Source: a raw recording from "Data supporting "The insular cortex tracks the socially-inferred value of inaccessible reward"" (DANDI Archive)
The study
The authors image the anterior insular cortex of awake male mice trained that a cue predicts a chocolate milkshake. On separate days the reward is out of reach while three, one or no other mice can get it, or is freely available. A test with innocuous and painful stimuli follows each session. They ask how the insula represents a reward only others can reach, and whether exclusion changes responses to pain.

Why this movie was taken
It is one of many recordings, collected to compare conditions and animals; this clip was not chosen for its content and may be uneventful. Mouse Cage20-M4 (C57BL/6J, wild-type, lowest social rank) is in the session where three others can get the reward. A head-mounted one-photon miniscope images GCaMP7f (brighter when neurons are active) through a GRIN lens. Left: fluorescence, fixed contrast. Right: same field, dF/F against each pixel's 25th percentile in this clip, -7.4% (black) to +66.6% (white). The clip covers 0 to 59.7 s, from 33.6 min into a 54 min recording; 200 frames, each averaging 3 raw frames, about 0.3 s apart. Cue times and scale are unknown. The stored movie was motion-corrected and apparently spatially filtered: dF/F is only relative, and dark halos around active cells may be artefacts. No bleaching correction was added.

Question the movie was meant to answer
Which parts of the field change in fluorescence during this minute, when, and are the changes local or shared?

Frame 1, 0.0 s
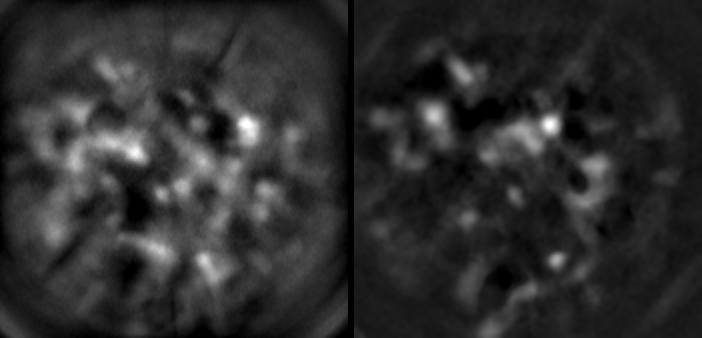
The anterior insula is a cortical area where excitatory and inhibitory neurons combine taste, visceral, pain and social signals with motivation. When a neuron here fires, voltage-gated channels let calcium in, GCaMP7f binds it and brightens, and the signal then fades over a fraction of a second to seconds as calcium is pumped out, so each flash is a slow, smoothed report of a burst of spikes. The recording asks how this population behaves while a low-ranking mouse is shut out of a milkshake that three others can reach. With cue times unknown, no flash can be tied to cue, reward or social events.

At the start, a scattered subset of the population is already above its own baseline. Several compact, round signals are probably single cell bodies, the strongest in the upper centre of the field, while wider patches probably mix neighbouring cells, neuropil and out-of-focus light. Most of the remaining tissue sits near baseline, so activity is local rather than field-wide. Resting brightness is a poor guide to activity: the brightest spot in the raw fluorescence shows little dF/F, whereas the strongest dF/F spot is only modest there. Dark linear gaps are probably blood vessels; dark halos may come from filtering.

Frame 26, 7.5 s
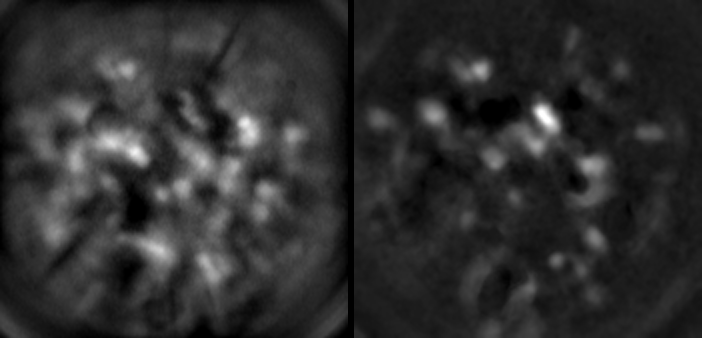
Activity is passing between individual neurons rather than rising across the population. At the upper-centre site, the round cell that was strongest at the start dims by about 2.4 s. An elongated signal then appears, overlapping its upper edge, and strengthens in two steps to 7.5 s. A second, adjacent neuron probably began firing while the first stayed partly active, though one-photon light cannot cleanly separate them. The vessels and neighbouring cells hold position, so a focus or motion shift is less likely.

That rise is not isolated: from about 3.0 to 4.5 s the bright upper-left cell, a cell at its left and the upper half of the right-of-centre crescent brighten with it, though they lie well apart. Brief common input could explain this, as could coincidence.

Other cells keep their own timing. A cell in the lower right switches on between 1.5 and 3.0 s, then declines slowly. In the upper-left pair, activity shifts from one lobe to the other, while a lower-centre cell and the streak at the lower margin fade. Several signals last for seconds, longer than GCaMP7f needs to decay after a brief burst, which suggests continued spiking. The mixture of rises and falls argues against one shared input driving the whole field.

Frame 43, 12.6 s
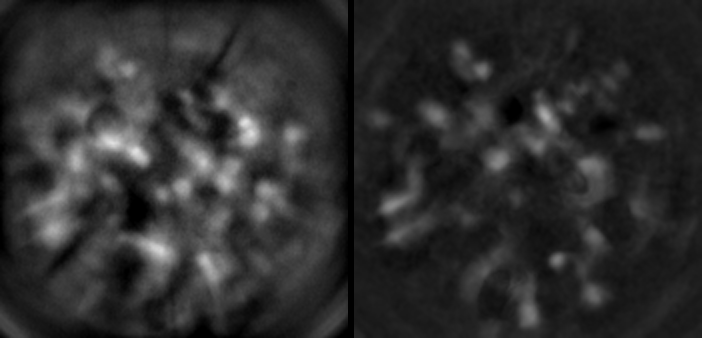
Activity is moving to a different part of the insular population as the earlier leader winds down. The elongated upper-centre neuron stays near its peak until 8.4 s, then falls by about half over four seconds. GCaMP7f should clear faster than that after an abrupt stop (half-decay about 0.3 s in fly neurons, PMC10060165), so firing probably tapered off.

Meanwhile, a lower-centre cell that had been fading doubles its signal by about 9.3 s, probably with renewed firing. Tissue at the left edge switches on from about 8.7 s and strengthens to about 11.7 s, and a parallel band follows from about 9.9 s. These streaks probably mix several cells or their processes, perhaps stretched by the lens edge. They run roughly parallel to a nearby vessel, so a small tissue or blood-flow change could contribute.

At around 10.8 s a round central cell, one at the lower margin and one at the lower right also brighten. By 12.6 s a third spot glows just beyond the upper-left pair, while the lobe beside it keeps fading, so this is probably another neuron. These loosely clustered onsets could reflect partly shared input, but other cells hold steady or dim, so this is no field-wide response.

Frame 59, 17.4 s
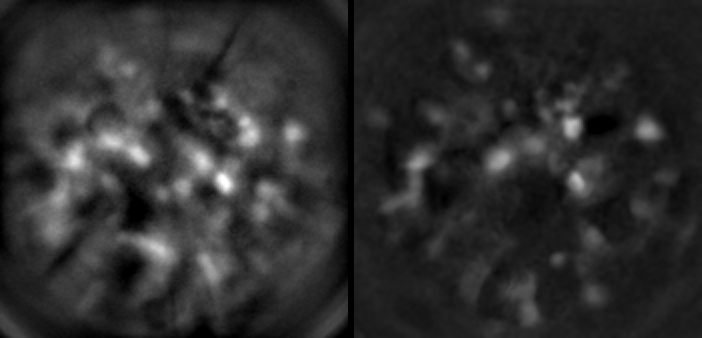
A new, loosely synchronised group of insular neurons is taking over as the elongated upper-centre cell fades further. From about 15.6 s, a compact cell just below and to the right of it switches on, and a cell farther toward the right edge strengthens by 16.5 s. The central round cell dips around 15.9 to 16.5 s, then rebounds sharply by 17.4 s, as a renewed burst of spikes would produce. Shared input may have recruited these separated cells, but chance overlap is possible.

Right of centre, a diffuse glow gives way to a compact source at its edge. A dark spot there fills in abruptly between about 12.3 and 13.2 s, holds, then climbs again from about 15.3 s, so one neuron probably resumed firing in two steps while out-of-focus neighbours quietened. At the left edge, the upper end of the bent streak brightens as its lower end and the parallel band dim. This supports separate cells or processes over a uniform blood-flow change. Cells along the lower margin and lower right decline slightly meanwhile, so recruitment remains selective.

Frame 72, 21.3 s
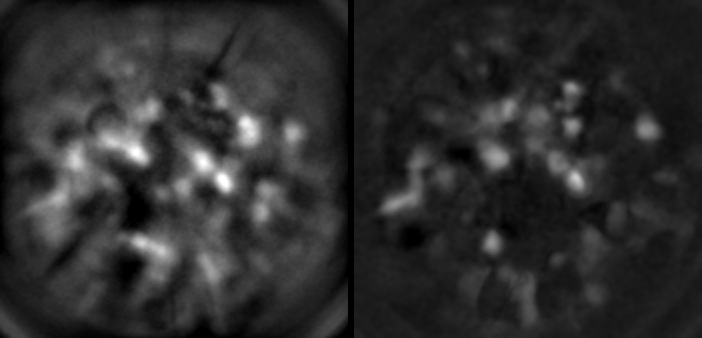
The insular population is reshuffling which neurons are active, with onsets staggered over about three seconds. A compact lower-centre cell begins to brighten around 18 s, strengthens until about 20.4 s and then stays up, probably through continued firing. By 20.1 s a small cell at the top of the upper-centre cluster has also strengthened, while the compact cell below it fades. A patch left of that cluster follows from 20.1 to 21.3 s, and a neighbour of the right-of-centre source builds gradually. A faint lower-right cell also appears around 19.2 s.

At the left edge, the lower arm of the bent streak recovers by 18.6 s as its upper end weakens, reversing the earlier shift and again suggesting separate sources. The deepening dark spot beneath it may be a filtering halo rather than silenced cells. Next to the upper-centre cluster, however, a dark patch disappears from about 19.5 s as the raw signal there rises. This is the site with the brightest raw fluorescence, which had drifted down since the start, so a cell there may have resumed firing.

The central cell's signal declines on one side and, from about 20.4 s, brightens on the other, perhaps because an overlapping neighbour now contributes. The upper-left pair fades, so activity remains local.

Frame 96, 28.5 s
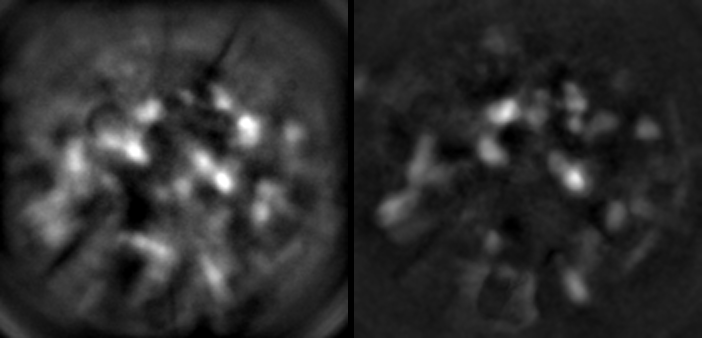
The insular population stays active while its leading neurons change again. Upper left of centre, one cell strengthens through 22.5 s to about 24.9 s and remains bright, probably through repeated spiking, while its lower neighbour stays active with less change. The lower-centre cell fades gradually, consistent with tapering firing. The faint lower-right cell steps up by about 22.5 s and then holds at a low level.

From about 25 s a second group emerges: a different cell, at the lower margin right of the midline, switches on and peaks at 27.3 s, the patch beside the upper-centre cluster strengthens, and a thin streak near the right margin brightens. Common input could link these sites, though the streak might instead reflect a process or slight tissue movement. The strong right-of-centre neuron weakens to about 27.3 s but rebounds at 28.5 s, probably with renewed firing.

At the left edge, the lower arm peaks around 26.1 s, then dims as its upper arm and the tissue below brighten. The earlier dark spot there largely vanished by 22.5 s while the streak stayed bright, so a halo from the streak alone explains it less well.

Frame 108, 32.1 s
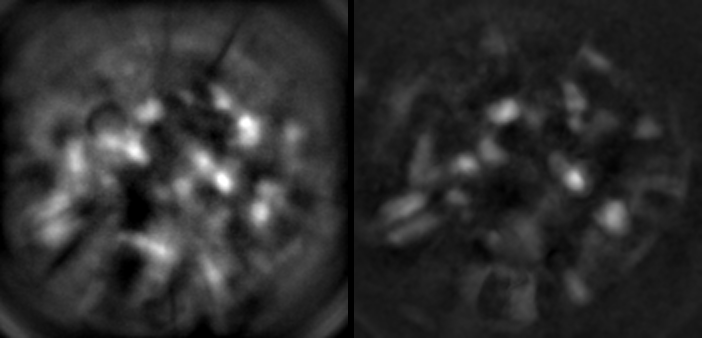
Insular activity is being handed from established neurons to newly recruited ones. Between the left-edge streak and the pair at upper left of centre, a compact cell switches on just after 28.5 s, builds until about 30.6 s and then eases only slightly, probably through continued spiking. A smaller cell below it follows from about 31.2 s. The lower-right cell, faintly active until now, more than doubles between 30.3 and 32.1 s, as the dark patch beside it fills in. Meanwhile, the upper-left-of-centre pair, the right-of-centre neuron and the lower-margin cell dim gradually, consistent with slowing firing.

A diffuse lower-centre glow grows from about 29.1 s, probably from neuropil or out-of-focus cells.

At the left edge, the broad lower signal resolves into two parallel bands as the lower one strengthens. A thin line along the upper vessel, a streak beside it and faint arcs near both side margins also appear. Slight tissue movement or vessel change could explain these edge signals, so they are weaker evidence for spiking than the compact cells.

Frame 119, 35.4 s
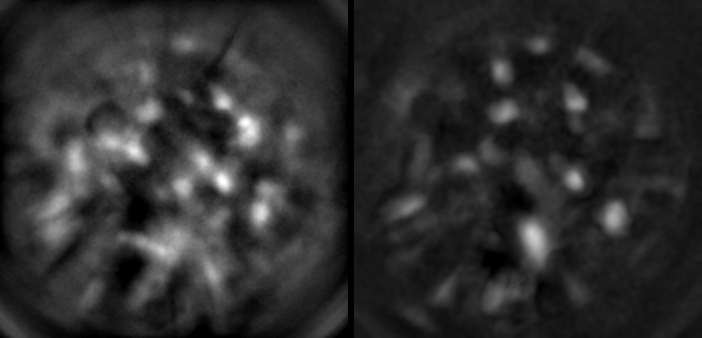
The insula is recruiting a new set of neurons, led by a lower-centre source whose firing probably builds over more than two seconds. From 33.0 s the diffuse glow there narrows into an elongated signal that climbs steadily to become one of the strongest by 35.4 s. GCaMP7f rises much faster after a single burst, so repeated spikes are probably adding calcium. The earlier glow may partly have been this source's first activity.

Two separate cells near the top of the field emerge at different rates: the uppermost brightens gradually from about 32.7 s, while the one below and to its left starts nearly a second later and climbs steeply from about 33.9 s. Their offset weakens the case for one common trigger. A central patch rises by 33.3 s and then levels off, and from about 34.2 s a faint patch at the lower margin begins to gain signal. The small left-side cell is nearly gone by 33.3 s, its larger neighbour dims, and the left-edge bands fade, whereas the lower-right cell stays active. Dark patches beside the brightening sites may be filtering halos, so they are weak evidence for inhibition.

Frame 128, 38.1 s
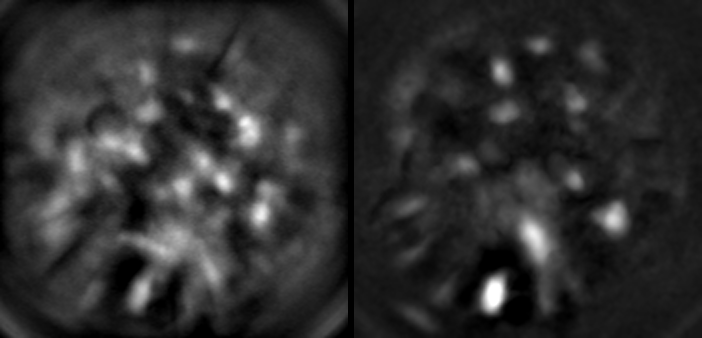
One insular neuron at the lower margin enters the strongest activity so far, probably through sustained or accelerating spiking. Its broad, faint patch condenses into a compact source by 36.0 s and climbs for about two seconds, reaching the top of the dF/F scale by 37.8 s. The raw fluorescence rises there too, so this is real added signal. The dark surround deepens and spreads in step with it, as a filtering halo would, so it is poor evidence that neighbours were silenced.

The lower-centre source plateaus around 36.3 s and then eases slightly, so the two ramps are staggered. Between it and the central cells, a diffuse glow spreads from about 37.2 s, probably from neuropil or out-of-focus neurons. The lower-right cell, flat until 37.5 s, then brightens again with a lobe on its inner side, so its own firing probably picks up, perhaps with an overlapping neighbour.

Meanwhile the right-of-centre neuron dims. Both top cells stay bright, the lower one climbing until about 36.6 s and then holding, so each probably keeps firing; their persistence does not show that they share a drive.

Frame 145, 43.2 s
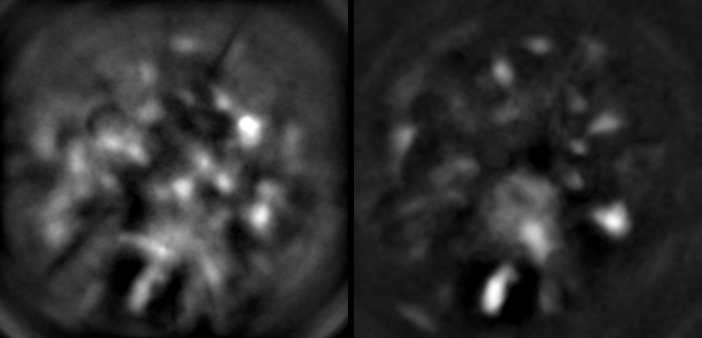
Insular activity is spreading from the two lower leaders into a broader local patch, while separate cells elsewhere join in. The diffuse glow above the lower-centre source strengthens until about 41.4 s as that source slowly fades and shortens, so the glow is not simply its scattered light. Neuropil input or several deeper, out-of-focus neurons probably add calcium there. By 43.2 s the glow has a darker middle, perhaps a less active cell body or uneven overlap.

The lower-margin cell stays at the top of the dF/F scale, hiding its true peak, then weakens slightly as a side arm emerges from about 41.4 s, possibly a process or neighbour. The lower-right cell climbs to about 39.3 s and then holds, consistent with sustained firing.

From about 39.9 s the site with the brightest raw fluorescence gains signal for the third time this minute, after smaller rises near 20 and 26 s, and to its highest level yet, so its neuron has probably resumed firing. A left-edge patch brightens further over similar seconds while the lower bands there fade, so recruitment remains selective.

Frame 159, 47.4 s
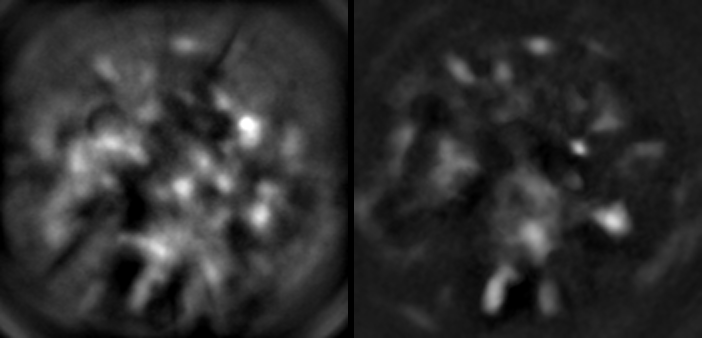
The two lower leaders are winding down while separate insular neurons are recruited. The lower-margin cell dims steadily over about four seconds, too slowly for GCaMP7f decay alone after an abrupt stop, so its firing is probably tapering. The dark surround on its outer side lifts as it fades, supporting a filtering halo over silenced neighbours. The lower-centre source and its glow also weaken gently, while the lower-right cell stays strong, consistent with continued firing.

A small cell right of centre brightens by 44.7 s and then holds near that level. An upper-left cell emerges around 45.0 s and strengthens to about 47 s, with a matching rise in raw fluorescence. It lies close to where one lobe of the upper-left pair glowed at the start, so the same neuron may be firing again after more than half a minute. A left-centre patch expands by 46.8 s as the lower-margin cell's inner neighbour brightens. These late onsets could share input, but the brightest raw site and left-edge patch fade meanwhile, so recruitment remains selective. The right-hand streak and the faint arc at the lower-right edge could reflect tissue movement.

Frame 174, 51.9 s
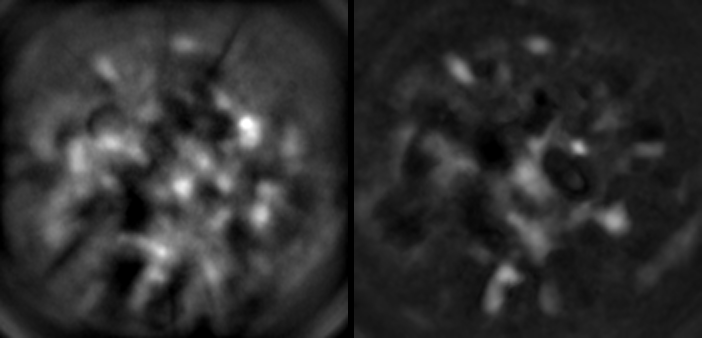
Firing in the insula is shifting from the lower leaders to a central source, as part of the earlier diffuse glow resolves into more local activity. At the glow's upper end, this source strengthens from 48.0 s to about 49.8 s, then eases slightly. Its gradual rise suggests repeated spiking in one neuron or a tight cluster, so the glow was probably partly out-of-focus light or overlapping cells rather than neuropil alone. The darker middle persists, now separating this source from the fading lower-centre one.

A thin arm extends from the lower-centre source by 49.8 s, and a branch above the central source emerges from 50.4 s. These could be processes or overlapping neighbours. At the lower margin, the inner arm brightens by 51.9 s while the main body fades, favouring a separate neighbour.

The upper-left cell peaks around 49.8 s, while its neighbour, the left-centre patch and the lower-right cell weaken. Dark patches deepening beside the central source may be filtering halos, so they do not establish inhibition.

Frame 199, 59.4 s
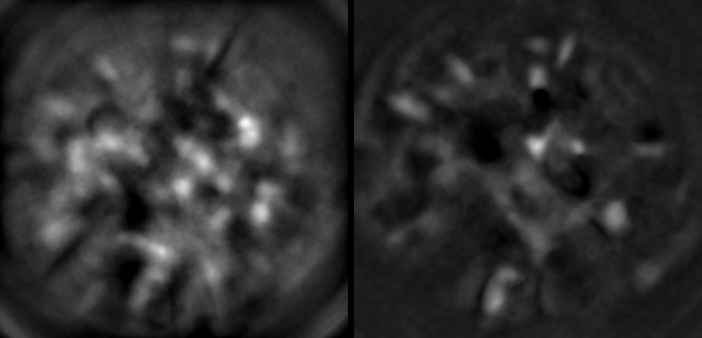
A neuron above the fading central source is now taking the lead, while other insular neurons join one by one. The branch seen there condenses into a compact signal by 53.1 s, climbs until about 54.6 s, then declines slowly but stays the brightest, as continued but slackening spiking would produce. Its cell-like shape and separate timing favour an overlapping neighbour over a process of the central source.

Left of centre, the diffuse patch sharpens and peaks around 54.6 s, then fades. A lower-left streak follows, peaking near 55.8 s with a matching raw rise. Near the top, a narrow cell emerges from about 53.5 s and a compact one from about 57 s. From about 58 s a far upper-left cell climbs steadily, and the lower-margin cell starts to recover, probably with renewed firing. The dark spot under the compact top cell deepened seconds before that cell appeared, so its halo cannot be the initial cause; it darkened as the new leader rose nearby, whose halo might contribute.

The lower-right cell stays active while the upper-left cell dims. Across this minute, activity remained mostly local and staggered: loose clusters might share input, but no field-wide response appeared.

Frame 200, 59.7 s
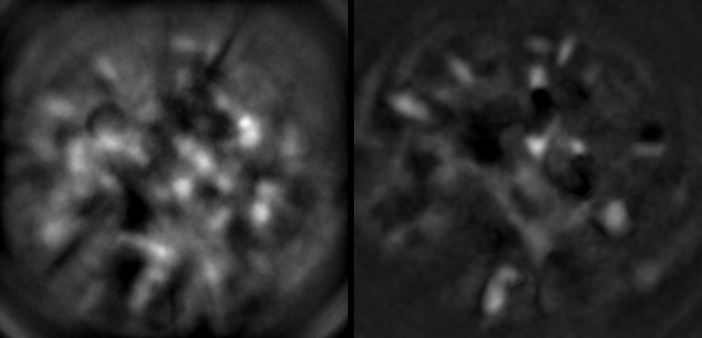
The insular population is almost unchanged over this last 0.3 s: the same scattered neurons remain active, including the one above the central source, the lower-right cell and the compact top cell. Two sites keep moving. The far upper-left cell brightens by another step of the climb it has followed for about two seconds, well above its usual frame-to-frame variation, and the lower-margin cell also continues its recovery, so both neurons are probably still firing repeatedly. GCaMP7f signal can outlast spiking by about this interval, so steadiness elsewhere shows that calcium is still raised, not that each cell is still firing.

Spatial filtering may remove broad, shared fluorescence changes: brightness averaged over the whole field varied by only about 1% all minute, even while single cells changed greatly and their surrounds darkened. The movie therefore shows local, staggered activity well but cannot rule out a common signal beneath it. Without cue times, the clip also cannot say whether any of these cells responded to the reward or to the other mice.

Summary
The anterior insula contains excitatory and inhibitory neurons that combine body, taste, pain and social signals. When they fire, calcium enters and GCaMP7f brightens, giving a slow, smoothed report of spiking. During this minute the population stayed active by changing members. At 0 s a few cells led, strongest in the upper centre. From about 3 s a neighbouring elongated source overtook it, together with rises at several distant sites, and held until about 8.4 s. Loosely clustered onsets followed near 11, 16 to 18 and 20 s. A lower-right cell appeared faintly near 19 s, strengthened at about 31 and 37.5 s, and remained active to the end; a separate lower-margin cell flared briefly around 27 s. A lower-centre source ramped from 33.0 to 36.3 s, then another lower-margin cell reached the top of the scale by 37.8 s, probably through repeated spiking. As both declined, a central source peaked near 49.5 s, and its upper neighbour took over from about 54 s. Late cells then appeared near the top and upper left, and the far upper-left one was still brightening in the last frame.

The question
The movie answers this partly. The changes were mostly local and staggered: the 0.0, 17.4, 35.4, 47.4 and 59.7 s frames each show a different set of bright sites, with most tissue near baseline. Raw fluorescence rose at several of them, including the lower-margin and upper-left cells. Among 38 separated sites, 7 to 13 were clearly raised at any moment, and at most seven rose within the same 1.2 s (around 17 to 18 s). That is no more than independent timing would give, whereas a shared transient in a quarter of the sites would have stood out. Smaller shared inputs remain possible, as in the joint rise from 3.0 s. No field-wide rise was seen, but spatial filtering could hide one. One-photon overlap limits single-cell assignment, and left-edge streaks may include movement or blood flow. A tone-only clip from the same mouse also shows changing sets of local sites, so such turnover is not peculiar to exclusion. The clip cannot link any change to cue, reward or social exclusion.

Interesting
The lower-right cell stayed raised for about 40 s while others turned over. It could carry a lasting state, such as motivation or arousal, or simply fire often. I am fairly sure of the prolonged signal, unsure of its cause. Cell extraction, spike inference and alignment to behaviour across the session would test it.

Activity passed from the lower-centre source to the central source and its upper neighbour between about 33 and 56 s. This could reflect a connected local sequence or independent firing. I have low confidence in a sequence. Checking whether the order repeats beyond shuffled timing, then two-photon imaging, would help.

The dark spot beneath the compact top cell deepened before that cell brightened, so that cell's halo cannot have started it. It darkened while the central source's upper neighbour was rising, so that neuron's halo might contribute; reduced firing or a vessel change are alternatives. I am moderately sure of the timing, not of inhibition. Unfiltered data, a calcium-independent channel and two-photon imaging could separate these.

